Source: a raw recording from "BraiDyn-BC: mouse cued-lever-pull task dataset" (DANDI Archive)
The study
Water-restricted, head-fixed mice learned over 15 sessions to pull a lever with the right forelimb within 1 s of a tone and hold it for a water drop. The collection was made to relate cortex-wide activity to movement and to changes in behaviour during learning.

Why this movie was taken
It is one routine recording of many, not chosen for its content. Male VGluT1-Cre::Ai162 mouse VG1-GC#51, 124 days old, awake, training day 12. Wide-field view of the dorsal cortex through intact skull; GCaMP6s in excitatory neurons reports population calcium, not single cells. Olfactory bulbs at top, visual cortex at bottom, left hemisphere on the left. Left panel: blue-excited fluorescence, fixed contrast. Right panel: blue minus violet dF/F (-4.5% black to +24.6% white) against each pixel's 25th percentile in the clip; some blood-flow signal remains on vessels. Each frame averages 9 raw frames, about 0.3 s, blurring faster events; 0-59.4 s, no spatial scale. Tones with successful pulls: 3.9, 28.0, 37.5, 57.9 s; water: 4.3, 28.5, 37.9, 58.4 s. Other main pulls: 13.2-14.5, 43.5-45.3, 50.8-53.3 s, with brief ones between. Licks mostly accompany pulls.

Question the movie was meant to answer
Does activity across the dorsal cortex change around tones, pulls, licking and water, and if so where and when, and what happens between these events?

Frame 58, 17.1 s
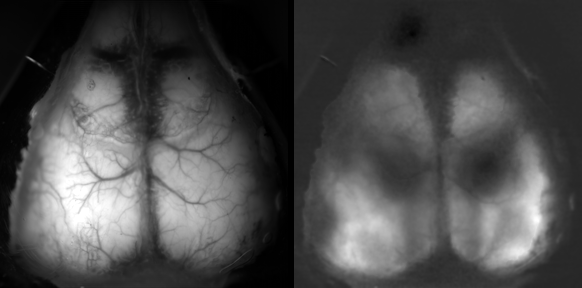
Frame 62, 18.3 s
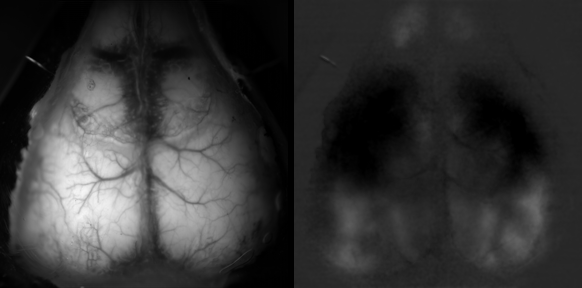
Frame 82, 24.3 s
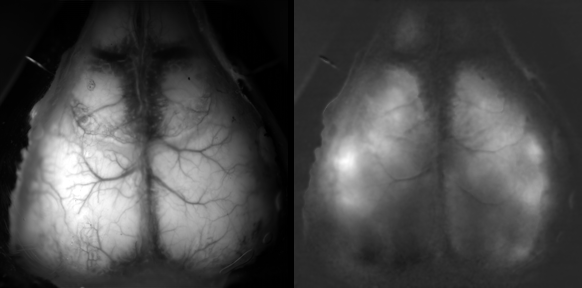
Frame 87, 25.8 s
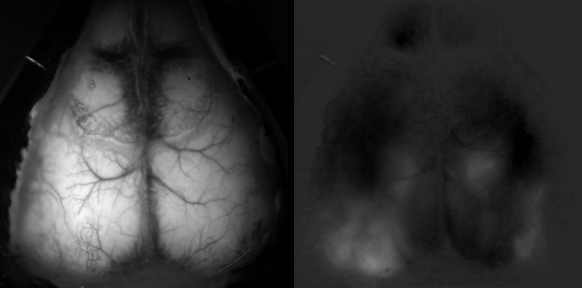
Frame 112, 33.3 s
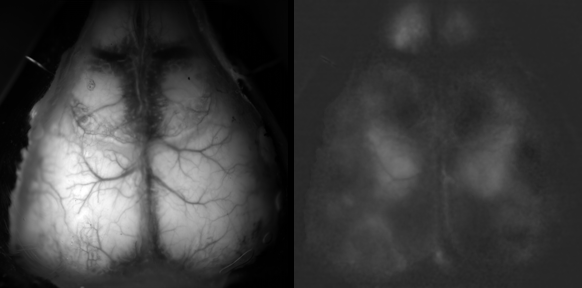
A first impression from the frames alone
Recurring cortex-wide surge that leaves out a sharply bounded limb-trunk core. Seen: four times visual, lateral and frontal populations surge within about 0.3-0.6 s while a paired limb core stays near or below baseline, most clearly at 36.6 and 57.0-57.6 s. No lever movement or lick is recorded at onset. The excluded territory closely resembles the one most active during lever holds (39.0, 52.8 s), so a functional module seems to be excluded, not a random patch. Established: quiet wakefulness has spontaneous cortex-wide events and movement drives limb cortex. Inference: an immobile, arousal-linked or expectant state in which limb input is withdrawn. The depth of the low depends partly on blood-flow correction (the uncorrected limb signal is 2-3% above baseline at 57.3 s), so exclusion is supported but active suppression is not.

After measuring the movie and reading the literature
Cortical surges that partly skip limb touch areas
In three of the four mice examined, some brief surges across the brain's surface, mostly while the mouse was not pulling or licking, involved the limb areas that are busiest during lever holding little or not at all, but other surges included them and the fourth mouse showed no such event.

What matters most for this finding could not be tested: there was no face, whisker, pupil or paw video and no EEG, so the cause is unknown. The wider claim that limb cortex is spared specifically in quiet also held only under some settings. It was significant in 4 of 6 within-movie permutations and failed at my original settings (p=0.169); pooling all events gave p=0.007 only with one mouse's rest session included.

What is seen is firm. In the focal movie four of four listed surges are real. In three, frontal, visual and retrosplenial cortex rose 5-18% in 0.6 s while the limb core rose -0.1 to 2.0%, or 1.0 to 3.7% before blood-flow correction. In the fourth, at 17.1 s, it took about 40% of the surrounding rise. The spared area overlaps the lever-hold area five to eight times more than chance. The edge is gradual, and the core still gains a little, which scattered light could supply (inference).

Uncorrected limb share below half of the rest occurs in 12 of 29 quiet surges and 3 of 28 near movement, in three of four mice; the fourth mouse has 0 of 5 quiet. The same mouse shows it at rest without tones, so tone expectation is not required, and there limb share slides from almost none to full. Limb is not the only area that can be missing: visual cortex is left out of 10 of 42 surges near movement.

The simplest account is that spontaneous surges recruit cortical modules to different degrees, and that limb cortex, with no limb movement, adds little in some. Small facial or eye movements or arousal may trigger them. Active suppression is not shown: the uncorrected limb signal rose slightly at all four onsets, although it dipped one frame after 36.3 s, and it fell outright in one event of another mouse (17.1 s, rec_16130760). Epileptiform activity fits poorly. Subtraction and display clipping deepen the low but do not create it; frame averaging and light summed over depth cannot make a hole.

The source passages I read describe no such events. The nearest paper opened, PMC5401891, has global wave motifs linking visual and frontal cortex, and PMC11136495 has a limb-and-arousal module apart from face regions. What is left as new is limb-hold cortex taking little part in some awake surges. The next test is to align such events to video across all sessions.

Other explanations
1. Facial movement, whisking, blink, saccade or an arousal jolt triggers the surge while limbs are still (about 45%; a version of the main explanation). For: 2-s load mean 0.3-0.7 in the bins of the four events; lateral, visual and frontal areas rise together. Untested without video.
2. Tone expectation or preparation to pull (about 10%). For: 36.3, 57.3 s and day-15 3.6 s come just before tones, and all four focal events precede a pull or lick by 0.2-1.7 s. Against: tones require 3-4 s without pulls, so timing is confounded; the pattern occurs at rest with no tones.
3. Active suppression of limb cortex (about 10%). For: limb falls at 17.1 s in rec_16130760 (ratio -0.61 uncorrected), and in the focal movie the uncorrected limb signal falls from 0.4 to -1.6% in the frame after 36.3 s. Against: at the four rises it is up 1-5%.
4. Projection, averaging or excerpting (under 5% for the exclusion itself). Subtraction and black clipping deepen the low, but uncorrected blue keeps the contrast. The 25th-percentile baseline shifts levels, hardly rises. Nine-frame averaging blurs order and duration but cannot make a spatial hole. Depth-summed light would fill the hole, not make it. Excerpting to one minute does limit the counts.
5. Epileptiform GCaMP events (about 5%). For: 57.3 s is large and brief (uncorrected M2 3.6, 23.4, 10.2, 0.6%). Against: published events are largest in anterolateral somatosensory-motor cortex; the authors report none.
6. Drowsiness or slow waves (about 15%). For: repeated surges at rest, posterior lead. Against: the mouse pulls within 0.3 s of the 57.9 s tone. No EEG.

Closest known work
Nearest: PMC5401891 (opened, passages). Voltage imaging from anaesthesia toward waking sorts global wave events into motifs; one starting in visual and secondary motor cortex and reaching primary motor cortex becomes more common toward awakening. Same: wide events with visual-frontal start. Differs: sedated, limb sparing not described in what I read. Left as new: the limb-trunk hold area taking little part in some such surges in awake mice.

PMC11136495 (opened, passages): in awake mice, cells correlated with arousal and movement concentrate in M1 and upper/lower limb cortex, less in barrel, nose and mouth regions, in an example session. Same: limb/movement module apart from whisk-related cells. Differs: cells, no limb-sparing surge.

PMC9653484 (opened, passages): main patterns split into visual+retrosplenial and somatosensory components across sleep and wake. Differs: state averages, no brief limb-sparing surge.

PMC7758730 (opened, passages): 3-6 Hz power lower in engaged trials, most in somatomotor cortex. Differs: power, not events.

PMC5604087 (opened, passages): aberrant GCaMP events, different spatial pattern.

PMC8802326 (search abstract only): fidgeting and sleep drive spontaneous signals.

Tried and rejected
Rejected: blood-flow correction as sole cause (uncorrected blue shows it); failed indicator (core rises 10-11% at pulls); repeated frames or saturation. Claims that I had to narrow: a rule across mice (0 of 5 quiet events in rec_16131125); a quiet-versus-movement difference (pooled p=0.007 did not survive dropping the rest session, 0.207, or within-movie permutation, 0.169, at the same settings; significant in 4 of 6 settings); limb as the only area left out; a distinct event class (continuum at rest). The one day-15 event is small, and its map correlates only 0.35-0.54 with the focal ones. Tone expectation could not be separated from time without pulling. Ten searches found no report of surges sparing limb cortex, limited to open papers matched on title and abstract.

